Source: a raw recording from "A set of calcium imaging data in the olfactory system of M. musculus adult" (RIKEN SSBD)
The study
The authors use in vivo two-photon GCaMP imaging in adult mice to record sensory neuron cell bodies, their axon terminals in olfactory bulb glomeruli, and mitral/tufted cell dendrites and cell bodies. The collection compares activity during nasal airflow (natural breathing, artificial sniffing or continuous flow) and during odors at several dilutions.

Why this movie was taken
It is one of a series of short scans of the dorsal bulb in an anesthetized mouse, filed under Fig. 2D, recording ongoing activity with no odor listed. GCaMP3 reports calcium in mitral/tufted cell dendrites in glomeruli. Both panels show the same 509 x 56 µm strip (0.66 µm per displayed pixel, enlarged 3x). Top, gray: lightly smoothed fluorescence at fixed contrast. Bottom: dF/F against the whole-movie mean, after a 5 µm blur: black no change, red +12%, yellow +32%, white +60% or more, blue -10%, cyan -20%. There are 120 frames, 0.061 s apart, from 0.0 to 7.3 s. Breathing or sniff times are unknown, and the airflow condition is not given. Motion and bleaching are not corrected and detector offset is not subtracted. The baseline includes any activity, so negative values need not mean inhibition. The strip may cut off structures at its edges.

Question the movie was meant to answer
Without a listed odor, does calcium in mitral/tufted dendrites change over time, and if so where in the strip and with what timing?

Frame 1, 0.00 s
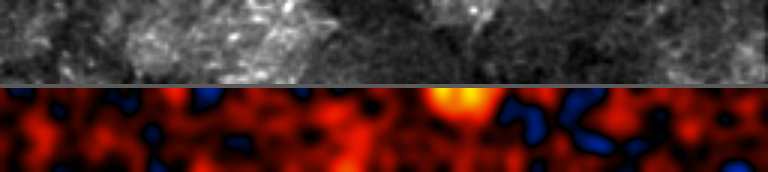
Mitral and tufted cells, the output neurons of the olfactory bulb, each send an apical dendrite into a glomerulus, where it branches into a tuft. Axons of sensory neurons that express one odorant receptor release glutamate there, so each glomerulus acts as one input channel, shaped by periglomerular and short-axon cell inhibition. Glutamate and dendritic spikes let calcium into the tufts, and GCaMP3 reports this with a lag of a few hundred milliseconds at most. In other work, nasal airflow alone drives some glomeruli, partly because sensory neurons respond to mechanical force, and the bulb also has intrinsic rhythms. This scan asks whether the tufts are active with no odor listed.

The strip crosses a broad patch of GCaMP3-rich neuropil with bright dendritic fragments, probably one or more glomeruli, then dimmer tissue and a compact tuft cut off by the strip's edge. That compact tuft is already calcium-loaded, roughly 30% above its movie mean, while its neighbors show only weak, patchy elevation. One glomerular channel therefore seems to be active, or decaying from activity before the scan began. The slight rise elsewhere could be low-level activity, noise or early-scan fluorescence before bleaching, and one frame cannot separate them.

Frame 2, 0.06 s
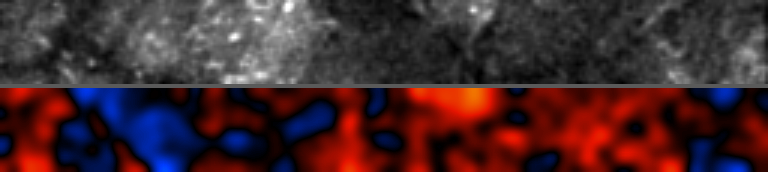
The compact tuft at the strip's edge is still calcium-loaded. It stays above its mean for a second scan in the same place, which makes a real signal in one glomerular channel more likely than chance noise. Its excess has slipped from roughly 30% to about 20%, as expected if calcium is being pumped out and GCaMP3 is releasing it after activity that began before the scan. The size of the drop fits: purified GCaMP3 lets go of calcium with a half-time near 130 ms at body temperature (rate 5.3 per second, PMC4630588), so losing about a quarter to a third of the signal in 61 ms needs no extra noise.

Elsewhere no dendrite shows a convincing rise, and the weak patches in the dim tissue beyond the tuft have rearranged within one frame, which fits photon noise better than excitation. The dip in the rounded patch of broad neuropil is different. It spans the patch, whose average falls from slightly above its mean to about 5% below, too wide a change for photon noise. Fading calcium or a small tissue movement could cause it, and with no earlier frames it cannot be called inhibition.

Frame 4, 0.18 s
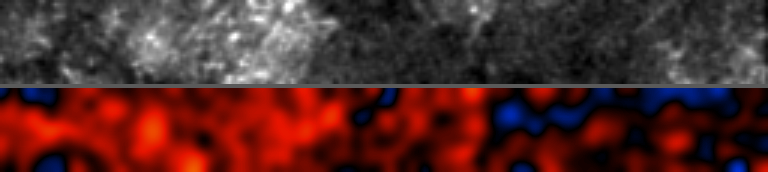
Calcium now appears to be rising across the dendrites of the broad neuropil. This is the first coordinated change in the scan. Its glomerular tissue went from patchy values around or below the mean to roughly 10-20% above it in about 120 ms. The part bordering the dim tissue was already slightly raised one scan earlier, while the rounded patch farther from that border rose mainly in the last 61 ms. One rise is too little to call a spread from that order.

Shared sensory input, perhaps from airflow, or an intrinsic bulb rhythm could recruit many tufts together, and GCaMP3 can begin rising this fast. The compact tuft meanwhile fell to about 10%, and the dim tissue beyond it returned toward its mean. These opposite changes argue against a uniform brightness shift, but not against tissue moving in depth, so the rise must persist to be convincing. If it does, the rounded patch's earlier dip would be the trough before it.

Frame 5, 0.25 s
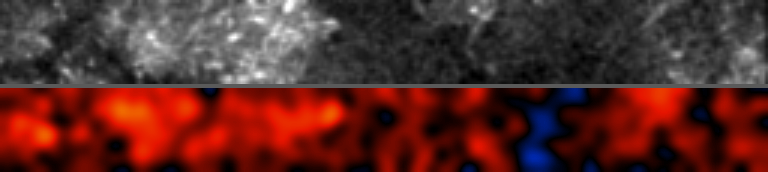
The dendrites of the broad glomerular neuropil hold their calcium rise, staying about 10-20% above the mean for a second scan. That persistence favors real shared activity over chance noise, with calcium entry probably still matching or slightly exceeding clearance. The hottest spots within the patch have moved since the last scan, so they do not identify individual dendrites or a direction of spread.

Tissue at the far end of the strip, beyond the compact tuft and dim region, may now be joining. Around a thin oblique process there, the signal goes from slightly below its mean to about 15% above it in 61 ms. A second glomerular channel recruited slightly later by the same drive would look like this, but so would noise or a small movement of that process, and only one scan shows it.

The compact tuft stays near its mean with only a weak excess, so its earlier signal was probably a separate, fading event. The dim tissue beside it remains slightly low, which makes a uniform brightness change unlikely.

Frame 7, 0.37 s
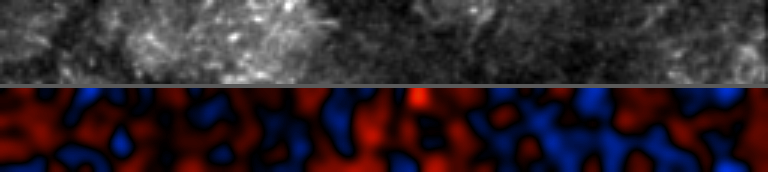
The dendrites of the broad glomerular neuropil lose their calcium signal together. From 10-20% above the mean, the excess weakens to roughly 5-12% within 61 ms, then nearly vanishes in the next scan, leaving small patches on either side of the mean. If this was activity, it was a brief shared burst, with calcium entry stopping and pumps and buffers clearing the tufts.

The fall is quick for GCaMP3 but not beyond it. The purified protein releases calcium with a half-time near 130 ms (PMC4630588), and reaching the movie mean is not the same as emptying the tufts, because that mean includes activity. The drop would fit if a quarter or more of the neuropil's fluorescence were calcium-dependent, which cannot be checked here. A small depth movement with heartbeat or breathing could also contribute, and recurrence at a steady interval would not by itself separate airflow-driven activity from movement.

Tissue around the oblique process at the far end also falls back to patchy values near its mean, so recruitment of a second channel is not supported. The compact tuft keeps only a small, localized excess.

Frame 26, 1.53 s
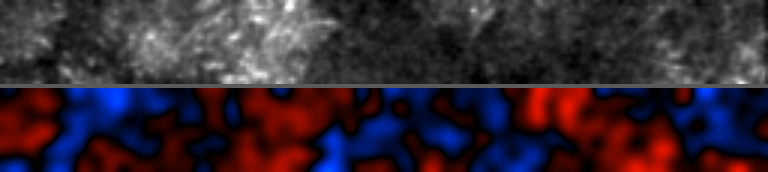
The mitral/tufted dendrites of the broad neuropil repeat their shared swing without settling at a new calcium level. After the first pulse it peaks again near 0.55, 0.92 and 1.23 s, with dips below the mean near 0.80 and 1.10 s. Four pulses about 0.33 s apart mean a repeating drive near 3 Hz, not chance. Anesthetized rodents breathe at 2-4 Hz, and most glomeruli and many tufted cells follow breathing there without odor (PMC7378796), so breathing is the leading suspect. The 1.23 s rise holds for about two scans, and the rounded patch sinks to 10-15% below its mean by 1.47 s before partly recovering. That fall, over some 200 ms, is slow enough for GCaMP3 to follow, although depth movement with each breath could also produce it.

As the neuropil falls, tissue from beyond the compact tuft toward the oblique process becomes active or shifts in focus, staying about 10-15% up in places from 1.41 to 1.53 s. That persistence weakens my dismissal of a later second channel. Different glomeruli can follow airflow at different phases in other work, but tissue tilting through focus could also produce opposite changes, and this dim tissue needs only a small absolute gain. The lasting dendritic layout is unchanged.

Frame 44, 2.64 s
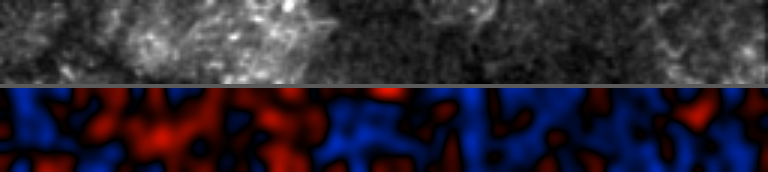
The mitral/tufted dendrites of the broad neuropil keep following the repeating drive. They reach about 10-15% above their mean near 1.66 s, the strongest cycle of this stretch, and again near 2.33 s, sink to a shared trough about 10-15% below it at 2.52-2.58 s, then are up again by 2.64 s. The spacing stays at 0.3-0.4 s, slower than a typical heartbeat, so heartbeat movement is unlikely. The neuropil at the far end of the strip swings in step but more weakly, while the dim tissue between barely follows, so the rhythm belongs to particular glomerular regions. Breathing could act through sensory neuron input or by moving the bulb.

The latest fall takes about 190 ms and the rise after it is quicker, an asymmetry expected of calcium entry followed by slower clearance.

One bright dendritic fragment at the strip's edge behaves differently. From 1.96 to about 2.5 s it stays raised, near 20% at its highest, right through the neuropil trough at 2.2 s, and is fading by 2.6 s. A longer bout of calcium in one dendrite, with the shared rhythm on top, would do this; a local shift in depth at the edge is the alternative.

The dim tissue beyond the compact tuft has lost its earlier rise, so a second channel remains unproven. Apart from that fragment, no dendrite holds a calcium gain.

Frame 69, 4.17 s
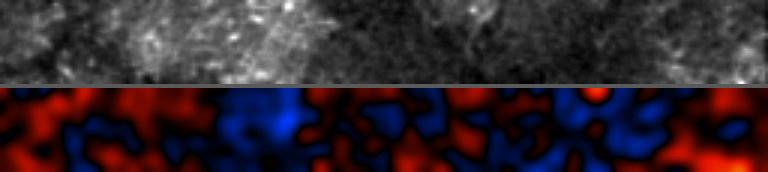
The mitral/tufted dendrites are still cycling, with no lasting gain, so whatever drives them is sustained but not accumulating. Peaks near 3.0, 3.4, 3.7 and 4.1 s keep the pace close to 3 Hz, and the deepest trough, near 3.25 s, takes the rounded patch of neuropil about 15% below its mean. In the latest cycle the patch peaks near 3.74 s, bottoms at 3.93 s and is positive again by 4.05 s.

The asymmetry noted earlier holds: each fall takes about 180-250 ms and each rise about 120-190 ms, the shape expected of brief calcium entry and slower clearance. The falls spread over three or four scans, which GCaMP3 can follow, so their speed is no argument for movement. A depth shift with each breath could still add to the signal.

The neuropil bordering the dim tissue recovers toward its mean by 3.99 s, while the rounded patch is still low, then dips again at 4.17 s as that patch stays slightly raised. Two glomeruli could follow breathing at slightly different phases, but tilting tissue could too. A dendritic fragment at the far edge is raised at 4.11-4.17 s, reaching roughly 20%, possibly from local activity.

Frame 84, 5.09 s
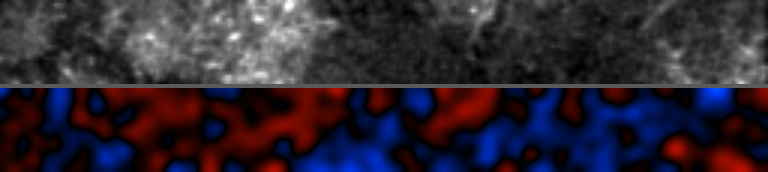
Two local calcium events now stand out from the shared rhythm. At the far edge, two dendritic fragments, the first already raised at 4.11 s, climb to about 25-30% near 4.4-4.5 s while a thin process between them also brightens. The brighter one stays up, with only small rhythmic dips, until about 4.85 s. Calcium held for more than half a second while the broad neuropil passes through two troughs suggests prolonged firing in one or a few cells.

The compact tuft then fires a shorter event, probably a brief burst in one glomerular channel. From near its mean at 4.78 s, it rises to about 15% at 4.85 s, peaks near 20-25% at 4.91-4.97 s and falls to about 5-10% by 5.09 s. That rise over two or three scans and fall by half in about 120 ms is roughly as quick as GCaMP3 allows, and it matches the decay seen at the start of the movie. The process running into the tuft brightens with it, as expected if calcium enters the parent dendrite too; a local focus shift could also do this, but the layout around the tuft does not otherwise change.

The broad neuropil completes its own cycle meanwhile: up at 4.78-4.85 s, about 10% low at 4.97-5.03 s, positive again at 5.09 s. The tuft stays raised through that trough, so shared brightness change cannot explain it, and routine breathing movement explains it poorly because earlier cycles lacked this peak. Sensory input or intrinsic dendritic bursting could drive either event.

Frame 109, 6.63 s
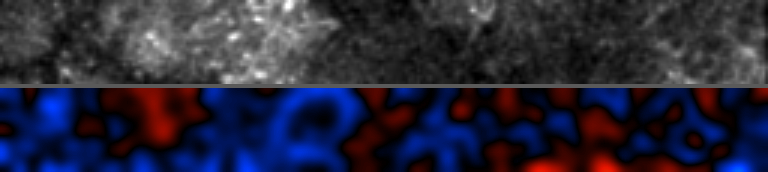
The mitral/tufted dendrites keep the same fast rhythm, but the broad neuropil now looks more like two units with slightly different timing. Its part bordering the dim tissue is already slightly low at 6.26 s while the rounded patch is still up, after peaking above 10% one scan earlier. Both reach a trough near -10% at 6.38 s. The rounded patch then climbs over two scans to about 5-10% above its mean by 6.50 s and remains slightly raised at 6.63 s, when the border part has dipped again. I saw the same order at 4.17 s. Across the cycles so far the border part runs ahead by roughly 20 ms, about a third of a scan, so two glomerular channels following a shared, probably breathing-linked drive at slightly different phases is more plausible. Tilting tissue could repeat this too. The steep rise does not itself point to movement, because calcium entry can be this quick.

The border part recovers only to around its mean in this cycle, from weaker drive, bleaching or a focus change. The compact tuft shows no second burst here, and the far-edge dendrites have lost their excess, so neither gained lasting calcium.

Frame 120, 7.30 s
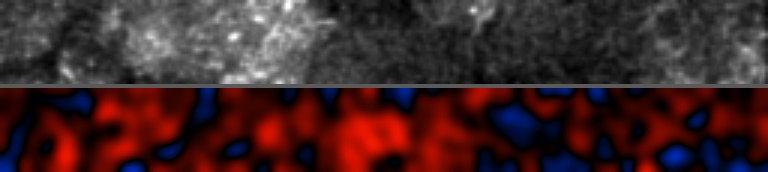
The mitral/tufted dendrites end the scan still cycling at about 3 Hz, with two regions again out of step. The broad neuropil loses its excess by 6.99 s and sits about 10% low at 7.05-7.12 s. Meanwhile the dim tissue from beyond the compact tuft to the oblique process climbs, reaching about 10% at 7.12-7.18 s. I saw this opposition near 1.5 s, so it is unlikely to be noise. Glomeruli following breathing at different phases would produce it, but so would a bulb tilting through focus. Most cycles lack so clear a rise there, so neither breathing phase nor routine tilt explains it fully.

Both parts of the broad neuropil then rise together to about 10% by 7.24 s, so bleaching probably did not cause the border part's weak recovery in my last note. At 7.30 s much of the strip is raised, most clearly the dim tissue before the tuft, while the thin processes show no reliable change.

The rhythm is clear, and its confinement to some glomerular regions favors a neural share, but movement is not excluded. The tuft's burst near 4.9 s and the longer far-edge event before it remain the best candidates for local dendritic activity.

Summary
Mitral and tufted cells branch into glomerular tufts, where sensory axons release glutamate and local interneurons shape the response. Calcium entering the tufts brightens GCaMP3, and clearance dims it again.

The signal in the broad neuropil, probably one or more glomeruli, cycled throughout the scan, with about 21 peaks from 0.25 to 7.24 s, one every 0.35 s (2.85 Hz). Averaged over its rounded patch, peaks were 4-12% above the mean and troughs 5-13% below, with no lasting gain or loss. Neuropil at the far end kept the same beat at less than half the size, while the dim tissue and compact tuft between barely followed. The tuft began about 30% up, faded within 0.2 s, and burst again at 4.85-5.03 s. Two sets of edge fragments stayed raised for longer, at 1.96-2.5 s and 4.1-4.85 s. The dim tissue toward the oblique process sometimes rose as the neuropil fell, near 1.5 and 7.1 s.

The pace suggests breathing: anesthetized rodents breathe at 2-4 Hz, and bulb neurons lock to it without odor (PMC7378796). Rises averaged 140 ms and falls 210 ms, a shape GCaMP3 can follow, so speed alone does not point to movement. The bulb does slide sideways with the rhythm, but only about 0.1 µm; depth movement cannot be measured here.

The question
Partly answered. GCaMP3 fluorescence clearly changes with no odor listed, most regularly in the broad neuropil and more weakly in the far-end neuropil, at 2.85 Hz. The part of the broad neuropil bordering the dim tissue runs about 20 ms ahead of the rounded patch. Local events, the best candidates for dendritic calcium, occur in the compact tuft (0.00 and 4.85-5.03 s) and in edge fragments (1.96-2.5 and 4.1-4.85 s). In the tuft's second event the onset was seen and the process running into it brightened too.

Whether the rhythm is all calcium is not settled. Its restriction to some regions, its quick rise and slower fall, and the same 2.7-2.9 Hz beat confined to parts of the strip in three companion scans favor a neural share. Breathing was not recorded and the airflow condition is unknown, so the movie cannot assign the rhythm to airflow.

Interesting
1. The neuropil rhythm keeps its spacing and size for 7 s. If it is neural, the drive is sustained and adapts little. I am confident of the rhythm, moderately so of a neural share. Record respiration alongside a calcium-insensitive red marker, then bypass the nose with a tracheal tube: a neural airflow response should stop, as respiration-locked rhythms do elsewhere (PMC8007577), while chest-driven movement should persist.

2. Single tufts or fragments fire, or seem to, apart from the rhythm, some for about 0.2 s and some for half a second or more. This could be intrinsic bursting or irregular sensory input. I am fairly confident that the events are local, less so of their source. Longer scans centered on them, with glutamate receptors blocked, would test whether they need synaptic input.

3. Neighboring regions differ in timing. The 20 ms lead within the broad neuropil is consistent, but a tilt could mimic it; the dim tissue's opposition is clear in only a few cycles. My confidence in a neural cause is low. Fast volumetric imaging with the red marker could separate these, and odor mapping could show whether the regions are distinct glomeruli.

